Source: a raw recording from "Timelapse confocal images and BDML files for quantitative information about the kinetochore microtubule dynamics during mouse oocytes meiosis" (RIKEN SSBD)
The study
The authors film live mouse oocytes in meiosis I to ask how Aurora B/C kinase and PP2A-B56 phosphatase regulate the attachment of kinetochores to microtubules.

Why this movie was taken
It is one of several oocytes in a series following kinetochores and chromosomes in an experiment with the Aurora B/C inhibitor AZD1152. The archive labels every oocyte as treated, but untreated controls may be mixed in, so this one's treatment is unconfirmed; dose and time of addition are unknown. Green: mEGFP-CENP-C (kinetochores). Red: H2B-mCherry (chromosomes). Microtubules are not labelled. Single panel: maximum projection of 17 planes 1 µm apart, so depth is lost; a 30 µm field, not the whole oocyte; 0.059 µm per pixel. There are 91 consecutive time points at an unknown interval, and the recording's last 30 are missing. File order was reversed so the movie should play forwards (inferred). Three segments are joined, with fixed contrast and no registration or bleaching correction. The field seems to be re-centred during imaging, so sudden whole-field shifts are probably not chromosome movement, and chromosomes can leave the imaged volume. Faint speckle is noise.

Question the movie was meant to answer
How do the positions and arrangement of kinetochores and chromosomes change over the recorded part of meiosis I?

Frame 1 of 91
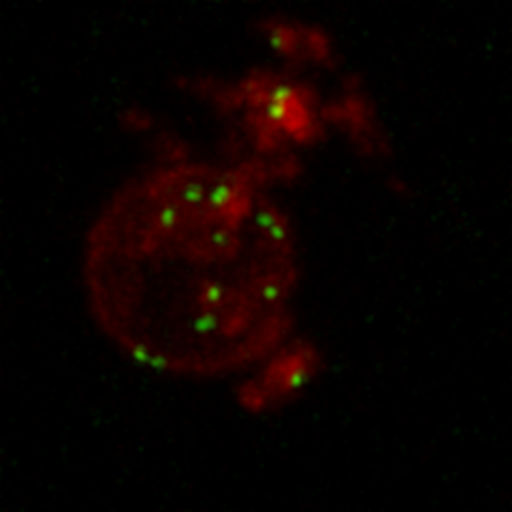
The oocyte is still in, or just leaving, its long arrest in prophase of meiosis I, with its chromosomes arranged around the nucleolus rather than on a spindle. H2B-mCherry forms a thin shell about 12 µm across around a dark interior, with looser masses extending off it. That size and pattern fit the "surrounded nucleolus" state of a fully grown germinal-vesicle oocyte [PMC10380668]. No separate, compact bivalents can be picked out yet. The nuclear envelope is unlabelled, so whether it has broken down cannot be judged.

A mouse oocyte carries 20 bivalents, each a pair of homologs joined by crossovers. Sister kinetochores normally act as one unit, giving 40 to attach. CENP-C, at the kinetochore base, shows only about 15 resolvable spots, many lying on the nucleolar shell and others in the outlying chromatin. Centromeres are probably clustered or overlapping in projection, and some may lie outside the volume.

Normally the envelope breaks down, chromosomes condense, microtubules assemble around them, and each bivalent is stretched between poles until anaphase separates homologs. Aurora B/C destabilises incorrect attachments by phosphorylating kinetochores; PP2A-B56 opposes it, stabilising attachment. AZD1152 would tip that balance, but this oocyte's treatment is unconfirmed, and this frame precedes any visible bipolar arrangement.

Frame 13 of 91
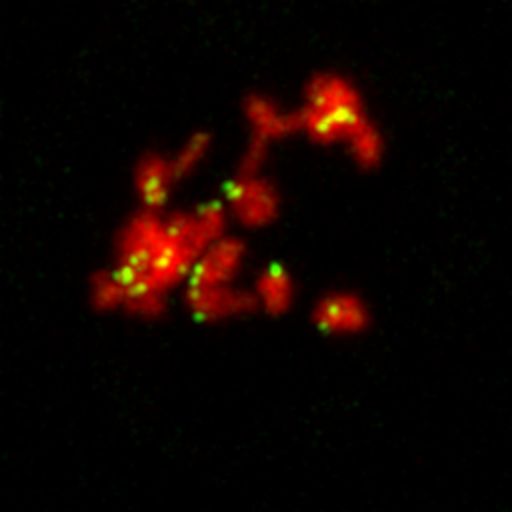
The oocyte has resumed meiosis: its nucleolus has probably been dismantled and its chromatin is condensing into chromosomes. The perinucleolar shell, still about 12 µm wide at frame 3, shrinks to roughly 8-9 µm by frame 5 and by frame 7 has collapsed into a compact mass with no dark core. Nucleolar disassembly normally accompanies CDK1 activation and envelope breakdown, so the envelope has probably opened around now, though both it and the nucleolus are unlabelled. H2B-mCherry brightens at fixed contrast, consistent with compaction; a maximum projection does not add up overlapping layers, so overlap alone would not do this.

From frame 9 the mass loosens, and by frame 13 several stubby bodies stand apart, while thin chromatin arms still reach between others. This slower phase is probably chromosome individualisation, helped by condensin. CENP-C now resolves into about 25-30 spots, many in short rows or at one end of a body, as expected for telocentric mouse chromosomes. More spots suggests clustered centromeres are separating. Kinetochores show no two-sided arrangement, so nothing yet indicates bipolar attachment or an AZD1152 effect.

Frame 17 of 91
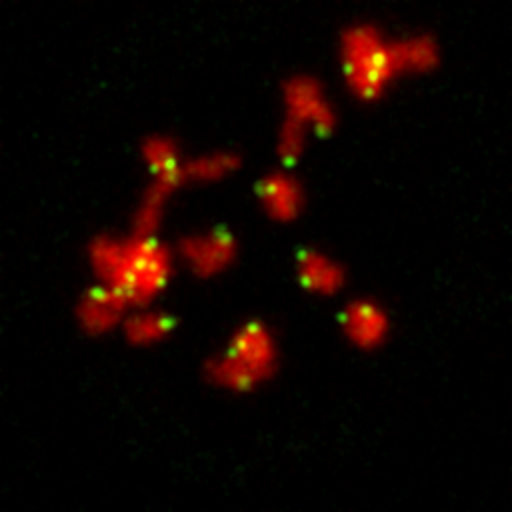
The condensed chromosomes are separating into individual bivalents and spreading outward, as in early prometaphase. The group widens steadily from about 17 to 21 µm, and an open centre appears. Around it, most isolated bodies turn their CENP-C ends inward and their arms outward. In other mouse oocytes, microtubules first assemble into an apolar, spherical spindle and chromosomes move along its surface [PMC12457643]. The same probably happens here, with arms pushed outside the ball, perhaps by chromokinesins, and kinetochores nearer its core, though the microtubules are unlabelled.

Contacts between neighbouring centromeres also come apart. One V-shaped bivalent frees one kinetochore-bearing end by frame 15 and the other by frame 17, leaving them about 2.7 µm apart; the thin chromatin between two clusters was its own arms. On a nearby body, one CENP-C spot resolves into two, still on the same side, so its homologs are not stretched toward opposite poles. A cluster still holds several chromosomes, and no bipolar axis or AZD1152 effect can be inferred.

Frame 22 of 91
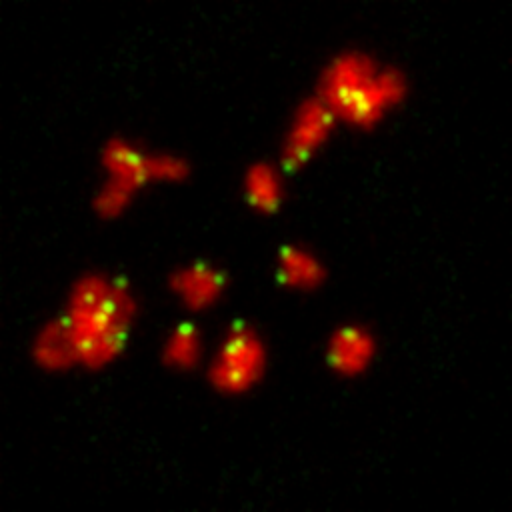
The oocyte remains in early prometaphase, rearranging its bivalents without yet establishing a bipolar axis. The largest cluster pulls free of the three-armed chromatin group by frame 19, leaving a gap of about 3 µm by frame 22. CENP-C stays gathered where the three arms meet, so several centromeres there are probably still associated. Those arms shorten from nearly 4 µm to under 3 µm and look thicker, suggesting continued condensation, although tilt in projection could contribute.

Individual bivalents also turn. On one small body near the V-shaped bivalent, the paired CENP-C spots move from its side to the end facing the open centre between frames 19 and 21, as if kinetochores were being drawn toward unseen microtubules. Pair spacing does not change uniformly: it grows to about 1.4 µm on the central body, but falls from 2.7 to about 1 µm on the V-shaped bivalent, whose arms close together. Such pairs still share one side or end, so these changes fit reorientation better than sustained opposing tension. AZD1152 treatment cannot be inferred.

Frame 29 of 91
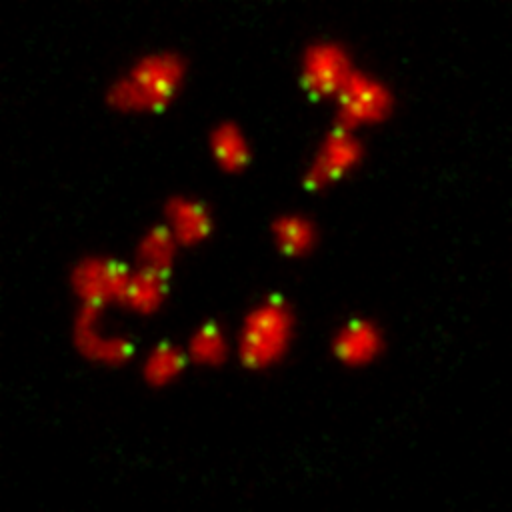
The oocyte is freeing its last clustered bivalents while still in prometaphase without a clear bipolar axis. The cluster beside the three-armed group opens stepwise. A long, bent bivalent emerges by frames 24-25 with CENP-C at each end, and a small one with two adjacent spots separates by frame 27. The bent bivalent is probably two telocentric homologs joined near their distal ends by a crossover. Both its kinetochores turn toward the group's interior, about 3.4 µm apart at frame 29, so it is not pulled straight between opposing poles.

The large distal cluster also parts into two bodies as its crowded CENP-C spreads into a row, then separate groups. About 35-38 spots now resolve, near the expected 40, supporting the idea that centromeres are coming apart. The three-armed group becomes compact, through tilt, condensation or both.

Most isolated bivalents still carry both kinetochores on one side, often facing inward. Chromosome-microtubule interactions probably drive this rearrangement, but attachment type and AZD1152 effects remain unresolved.

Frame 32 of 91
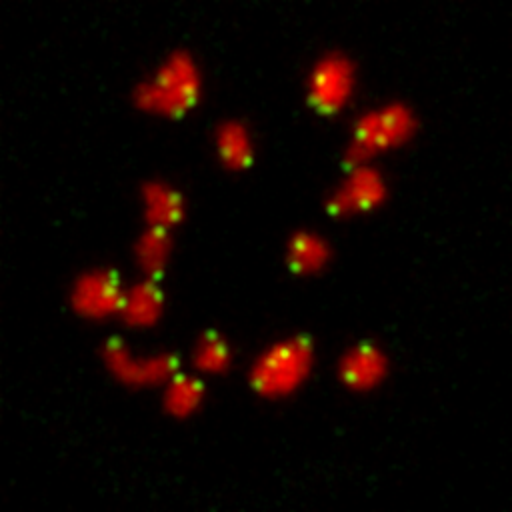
The bivalents are spreading into a looser ring with kinetochores facing its open centre, still in prometaphase. The group widens by about 1.5 µm in both directions, and opposite sides move apart, which a whole-field shift cannot explain. The likely drive is outward pushing on the arms by unseen microtubules and chromokinesins.

Remaining contacts give way stepwise. The large distal pair parts by frame 31, and the bent bivalent swings free of its cluster by frame 32. Its CENP-C ends open from about 3.4 to 4.1 µm at frame 31 and are back near 3.7 µm one frame later, so it mainly rotates, with only a brief opening. The four-spot body, probably two bivalents side by side, also turns until its CENP-C row faces inward. The innermost bivalent brings both spots to its centre-facing edge, and a nearby single spot resolves into two about 1.1 µm apart, through tilt or separation. Between 38 and 40 spots now resolve, close to one per expected kinetochore.

Same-side pairing persists, arguing against widespread bi-orientation. One slender body has CENP-C at both ends, about 2.5 µm apart throughout, but one spot may be a neighbour's. AZD1152 treatment remains undetermined.

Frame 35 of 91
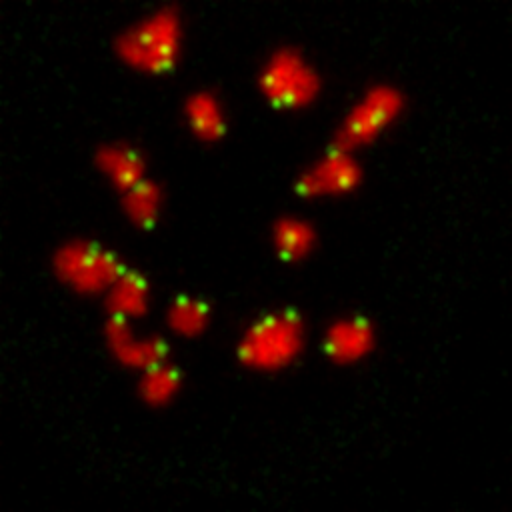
The oocyte's bivalents are still being rearranged in prometaphase, and now the group lengthens in one direction instead of spreading evenly. From the three-armed group to the bent bivalent's side it grows from about 21.5 to 23.5 µm, mostly by frame 34, while the perpendicular width barely changes. The two slender bivalents draw steadily away from the neighbouring cluster, opening a gap of about 3 µm between their kinetochores. Forces from an elongating microtubule array could do this, but no bipolar chromosome arrangement supports it yet.

The four-spot body finishes rolling, so its whole CENP-C row lines the centre-facing edge. Two other pairs widen gradually: from 1.9 to about 2.5 µm on the tapered body, whose tip kinetochore points into the centre, and similarly on the outermost bivalent beyond the four-spot body. Tension or tilt could explain this. The bent bivalent instead folds, its ends closing from 3.7 to 3.1 µm, so opposing tension is not general. AZD1152 treatment remains undetermined.

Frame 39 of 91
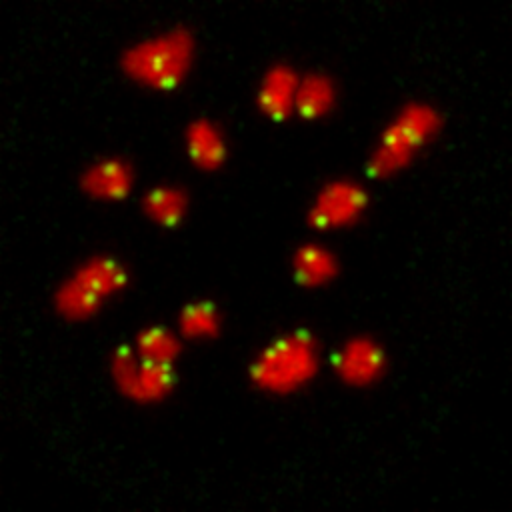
The bivalents are still separating and turning in prometaphase, now spreading crosswise. The group widens from about 20.7 to 22.8 µm, mostly by frame 37, but shortens slightly lengthwise, so the earlier lengthening was not the start of sustained spindle-like elongation.

Several contacts give way. The body beside the three-armed group splits by frame 37 into two bivalents, each with its own close CENP-C pair. The large distal body detaches from its neighbour by frame 38, and the two slender bivalents part. Unseen microtubules acting on arms or kinetochores probably drive this. Elsewhere, the bent bivalent and two neighbours draw together, though overlap in depth may exaggerate the contact.

The outermost bivalent rotates until its kinetochores lie nearly on opposite sides, while the tapered body becomes oval with CENP-C at its ends. These are possible early bi-orientation, but their spacings fluctuate around 2-2.6 µm without lasting growth. The four-spot body and others keep same-side kinetochores facing inward. AZD1152 treatment remains undetermined.

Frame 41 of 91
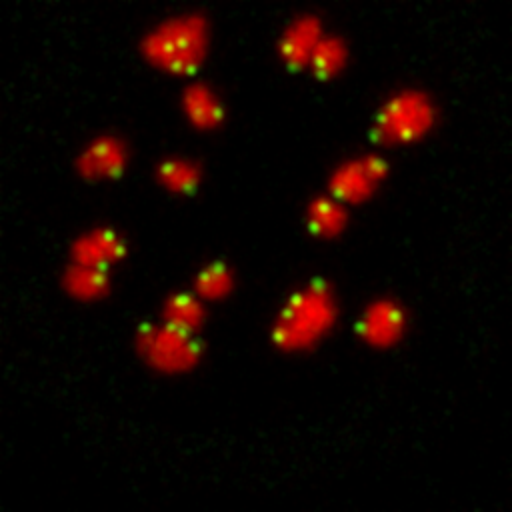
The oocyte is still in prometaphase, and its ring of bivalents has stopped widening. The group shrinks by about 1 µm in both directions, and some neighbours close in: the three-armed group and the bivalent just inside it end nearly touching, their centres about 6 µm apart at first and 4 µm at the end. Changing microtubule forces probably underlie this, but depth is lost and two intervals cannot establish congression.

The strongest sign of pulling is on the oval, formerly tapered bivalent. Its kinetochores go from about 2.5 to 3.0 then 2.8 µm apart, and chromatin behind the outward one is drawn into a knob, suggesting local tension, though tilt could contribute.

In the three-armed group, two tight CENP-C clusters open into four spots, consistent with at least two bivalents. The four-spot body keeps its inward row while turning, and the outermost bivalent's spacing only fluctuates (2.2-2.5 µm). No common spindle axis appears, and AZD1152 treatment remains undetermined.

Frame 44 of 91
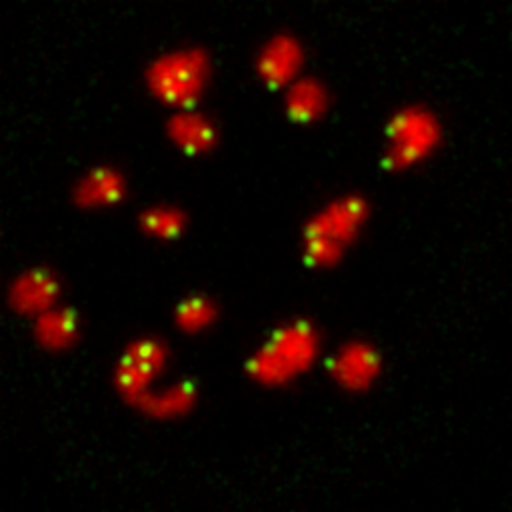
The oocyte is still in prometaphase, and its ring of bivalents is opening again, so the shrinkage at frame 41 was only a pause. The group widens steadily from about 22 to 25.5 µm, and by about 1.5 µm the other way. The paired bivalents beside the bent one move outward while keeping their kinetochores toward the centre. Unseen microtubules pushing on arms could drive this.

Clustered bivalents also loosen. The two at the ring's edge beyond the three-armed group move from about 2 to 3 µm apart, centre to centre. The large distal body becomes notched as its CENP-C sorts into two pairs, perhaps two bivalents parting. The bent bivalent and two neighbours stacked on one of its ends form a hook, with its free kinetochore clearly separated from the others.

The oval bivalent loses its knob, yet its kinetochores stay 2.6-2.9 µm apart, weakening the case for lasting tension there. The outermost bivalent stays near 2.4 µm, within its earlier fluctuation. The four-spot row still faces inward. No shared spindle axis appears, and AZD1152 treatment remains undetermined.

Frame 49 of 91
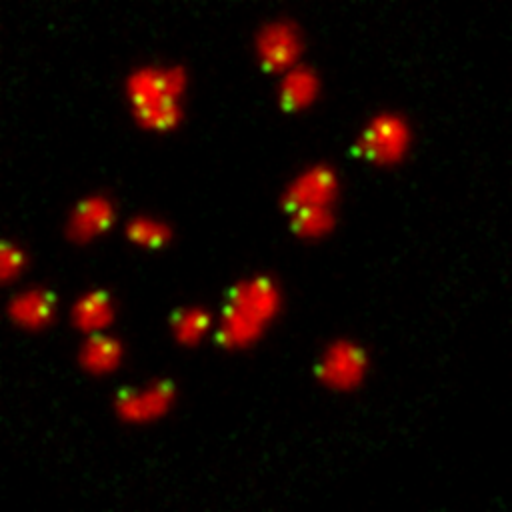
The oocyte frees another prometaphase cluster, while one small bivalent gives a possible early sign of tension. The bent bivalent and its two stacked neighbours line up in a column through frame 47, then part at frame 48 into two compact bivalents with close CENP-C pairs and a U-shaped one with both kinetochores facing inward, about 2.5 µm apart. About 40 spots resolve, fitting 20 bivalents, as they nearly have since before frame 35.

On the central bivalent, kinetochore spacing grows steadily from about 0.6 to 1.5 µm between frames 46 and 49, and the pair comes to span the body. Opposing pulls or rotation out of depth could explain this. The four-spot body moves inward beside it, its row intact.

The three-armed group and its inner neighbour merge in projection, perhaps only by overlap. The large distal body has not split. The oval and outermost bivalents show no lasting stretch, so no common spindle axis appears. AZD1152 treatment remains undetermined.

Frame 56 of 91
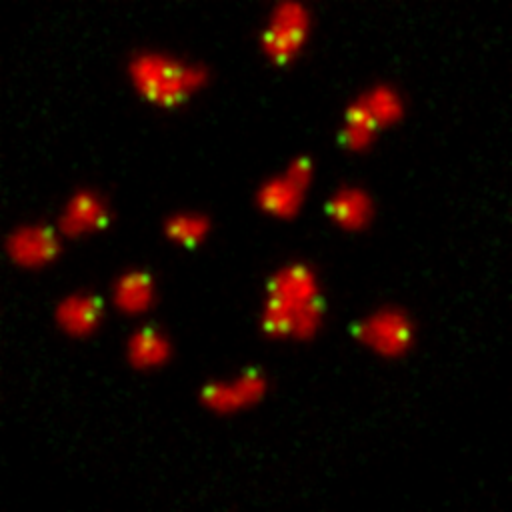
The oocyte is still in prometaphase, but one bivalent now shows a convincing local stretch. The oval bivalent leaves its neighbour by frame 53, then at frame 54 a narrow chromatin arm trails its outer kinetochore and CENP-C spacing jumps from about 2.7 to 3.5 µm, easing to 3.0 by frame 56. The neck suggests microtubule pulling more than tilt.

The central bivalent keeps widening as it meets the four-spot body, its kinetochores passing 1.8 µm apart at frame 51 and about 2.1 µm at frame 52. From frame 53 the two bodies merge in projection and their six kinetochores can no longer be paired with confidence, so how long that widening lasts is unknown. From frame 54 one CENP-C spot in the merged body crosses to its outer edge, breaking the all-inward arrangement, probably as a bivalent turns.

The large distal body draws out into two lobes. The ring also turns by some 5°, its opposite sides moving in opposite directions, while the bent bivalent slides further around it. Stretched bivalents share no axis, and AZD1152 treatment remains undetermined.

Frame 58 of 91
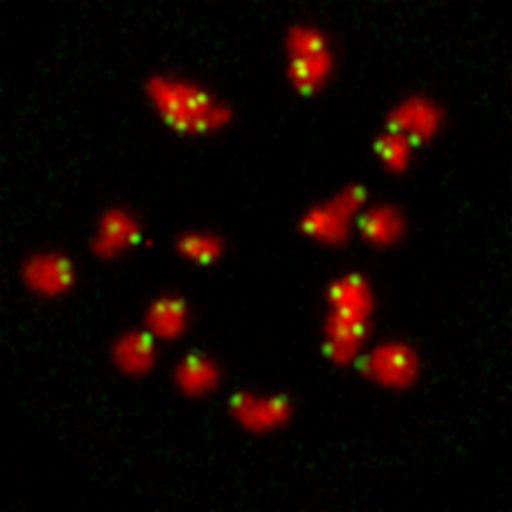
The oocyte remains in prometaphase, and the oval bivalent is stretching again. Its CENP-C spacing recovers from 3.0 to about 3.3 and then 3.5 µm, with an arm of chromatin still drawn out behind the outer kinetochore. Repeated pulling through microtubules is likely, so its tension is probably intermittent. The outermost bivalent does the opposite, its spacing falling from about 2.8 to 2.2 µm, by relaxation or tilt.

The merged body, thought to hold three bivalents, lengthens from about 4.3 to 5.3 µm and narrows. Its six kinetochores shift from a mostly inward row to a zigzag, so its bivalents are probably turning or sliding past one another. It and the oval bivalent each move about 2 µm away from the small slender bivalent inside the ring, widening the open centre. The two-lobed distal body also sorts its CENP-C into one pair per lobe, as two touching bivalents would.

No common spindle axis appears, and AZD1152 treatment remains undetermined.

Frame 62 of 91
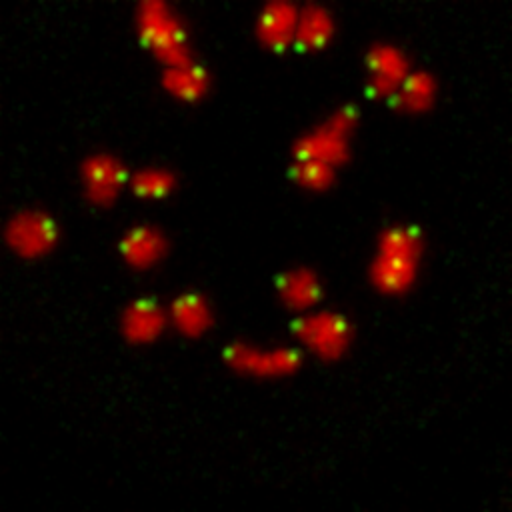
The oocyte frees more bivalents in prometaphase, and tension-like stretch now appears on several neighbours. The merged body sheds one bivalent by frame 60, CENP-C at opposite sides about 2 µm apart; it may be the former central bivalent, which was about that wide when it joined. It ends across a 3 µm gap from the remaining four-spot body. Two touching pairs beyond the oval bivalent resolve into separate bivalents by frame 61, and the three-armed group releases another by frame 62. Body and spot counts now fit 20 bivalents, though that group is cut by the field edge.

The bent bivalent straightens into a thin, shallow arc as its kinetochores part steadily from 2.5 to 3.8 µm, suggesting opposing microtubule pulls more than tilt alone. The oval bivalent holds 3.4-3.8 µm, its widest so far, while its compact neighbour slides past to its inner end.

The freed, outermost and bent bivalents have nearly parallel kinetochore axes, possibly local bi-orientation. However, the oval lies obliquely and others keep same-side pairs, so no common spindle axis is established. AZD1152 treatment remains undetermined.

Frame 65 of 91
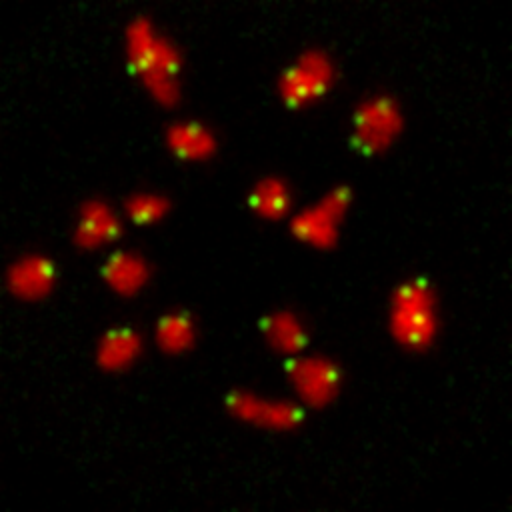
The oocyte is still in prometaphase, releasing bivalents while one local group keeps a shared orientation. The bivalents parted from the three-armed group by frame 63, and that group, now back within the field, carries about four CENP-C spots, fitting two bivalents and a total of 20.

The compact neighbour slides around the oval's inner end and breaks away at frame 65, having moved almost 3 µm into the open centre relative to the ring. The oval's kinetochore spacing meanwhile falls from about 3.7 to 3.1 µm. It remains tapered, so tension has probably eased, though tilt could contribute.

The bent bivalent stays extended at 3.7-4.0 µm. It, the outermost and the recently freed bivalent turn together by frame 63 and remain nearly parallel, consistent with local bi-orientation on unseen microtubules. Elsewhere, two neighbouring pairs overlap into single bodies, and several bivalents keep same-side kinetochores. No ring-wide spindle axis appears, and AZD1152 treatment remains undetermined.

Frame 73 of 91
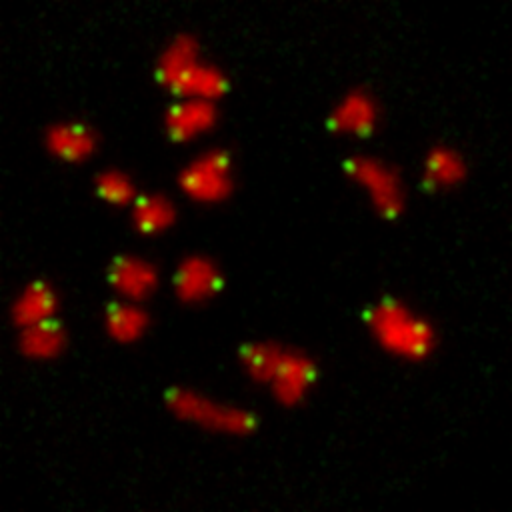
Some bivalents now cross the ring's interior, while a few others come under stronger, longer-lasting stretch, though the oocyte remains in prometaphase. Both overlapping pairs part. One separates by frame 68, and its members end nearly 10 µm apart. The other resolves by frame 72 into a compact bivalent and a long one with CENP-C at its ends, about 3.7 µm apart. The oval and its former neighbour travel 6-7 µm across the centre while the four-spot body shifts under 1.5 µm, so this is real transport, probably along microtubules.

The bent bivalent lengthens by frame 68 and holds 4.7-5.2 µm, up from about 4.0. It stays nearly parallel to the freed and outermost bivalents, now overlapping, which strengthens the case for local bi-orientation. The oval instead stretches to about 4 µm at frame 68, then rounds up at 2.2 µm, probably through lost tension, with tilt possible.

Other bivalents keep same-side kinetochores and no plate forms; AZD1152 treatment remains undetermined.

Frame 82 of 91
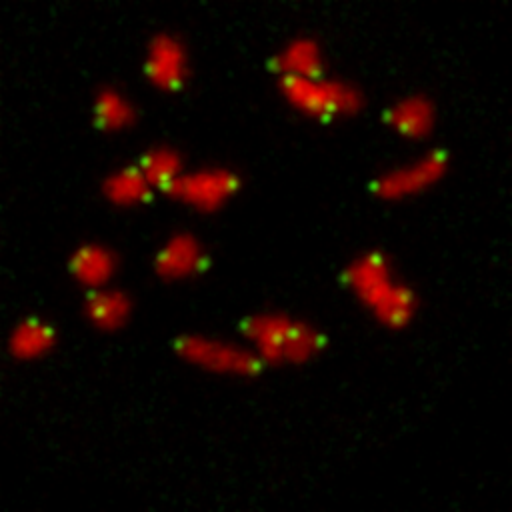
The oocyte is still in prometaphase, but a shared orientation now reaches beyond the bent bivalent's group. The oval bivalent stretches again, its kinetochores parting fairly steadily from about 2.4 µm at frame 76 to 4.0 µm, with chromatin tapering toward the inner one, so its earlier rounding was temporary. Renewed microtubule tension is likely. Its axis now lies within about 25° of those of the bent bivalent (still 4.6 µm or more) and the two beside it, suggesting local bi-orientation is spreading. Its former neighbour, now touching its inner end, does not join in: that pair lies some 40° off, only about 1.5 µm apart.

The other long bivalent, by contrast, folds until both kinetochores face inward about 2.1 µm apart at frame 81. It reopens to 4.3 µm one frame later, turned some 85°, as if an attachment had been remade, though tilt could contribute.

Bivalents also keep changing neighbours: one leaves the three-armed group by frame 76 and ends about 9 µm from it, while another crosses over to dock on that group by frame 77. One leaves the field, so 19 remain. Many same-side pairs persist and no plate forms; AZD1152 treatment remains undetermined.

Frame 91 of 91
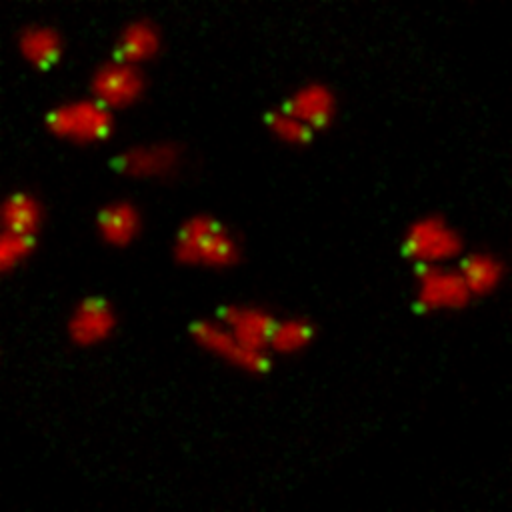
One long bivalent now crosses the ring, giving the clearest directed transport of the movie, though the oocyte still ends in prometaphase. The bivalent that had folded and reopened travels about 12 µm relative to the bent bivalent by frame 89, while compact bivalents on that side of the ring shift only 2-3 µm the same way and the oval about 6 µm. It moves roughly along its own axis, one kinetochore leading, while its CENP-C spacing grows from about 4.3 to 4.8 µm. Probably microtubules pull the leading kinetochore while attachment or drag holds the trailing one. It then fades at frame 91, most likely leaving the imaged depth, as another bivalent did at frame 88 before reappearing.

Neighbours keep exchanging: the distal cluster on the ring's opposite side breaks up by frame 87, and the oval's former neighbour slips past the oval by frame 84, then merges with an inner bivalent into a four-spot body.

The bent bivalent stays at about 4.5-5.2 µm, but the oval relaxes from 4.0 to about 3.1 µm, so its tension remains intermittent. Many same-side pairs persist, and no plate or homolog separation appears. Treatment with AZD1152 and later alignment cannot be judged from this record.

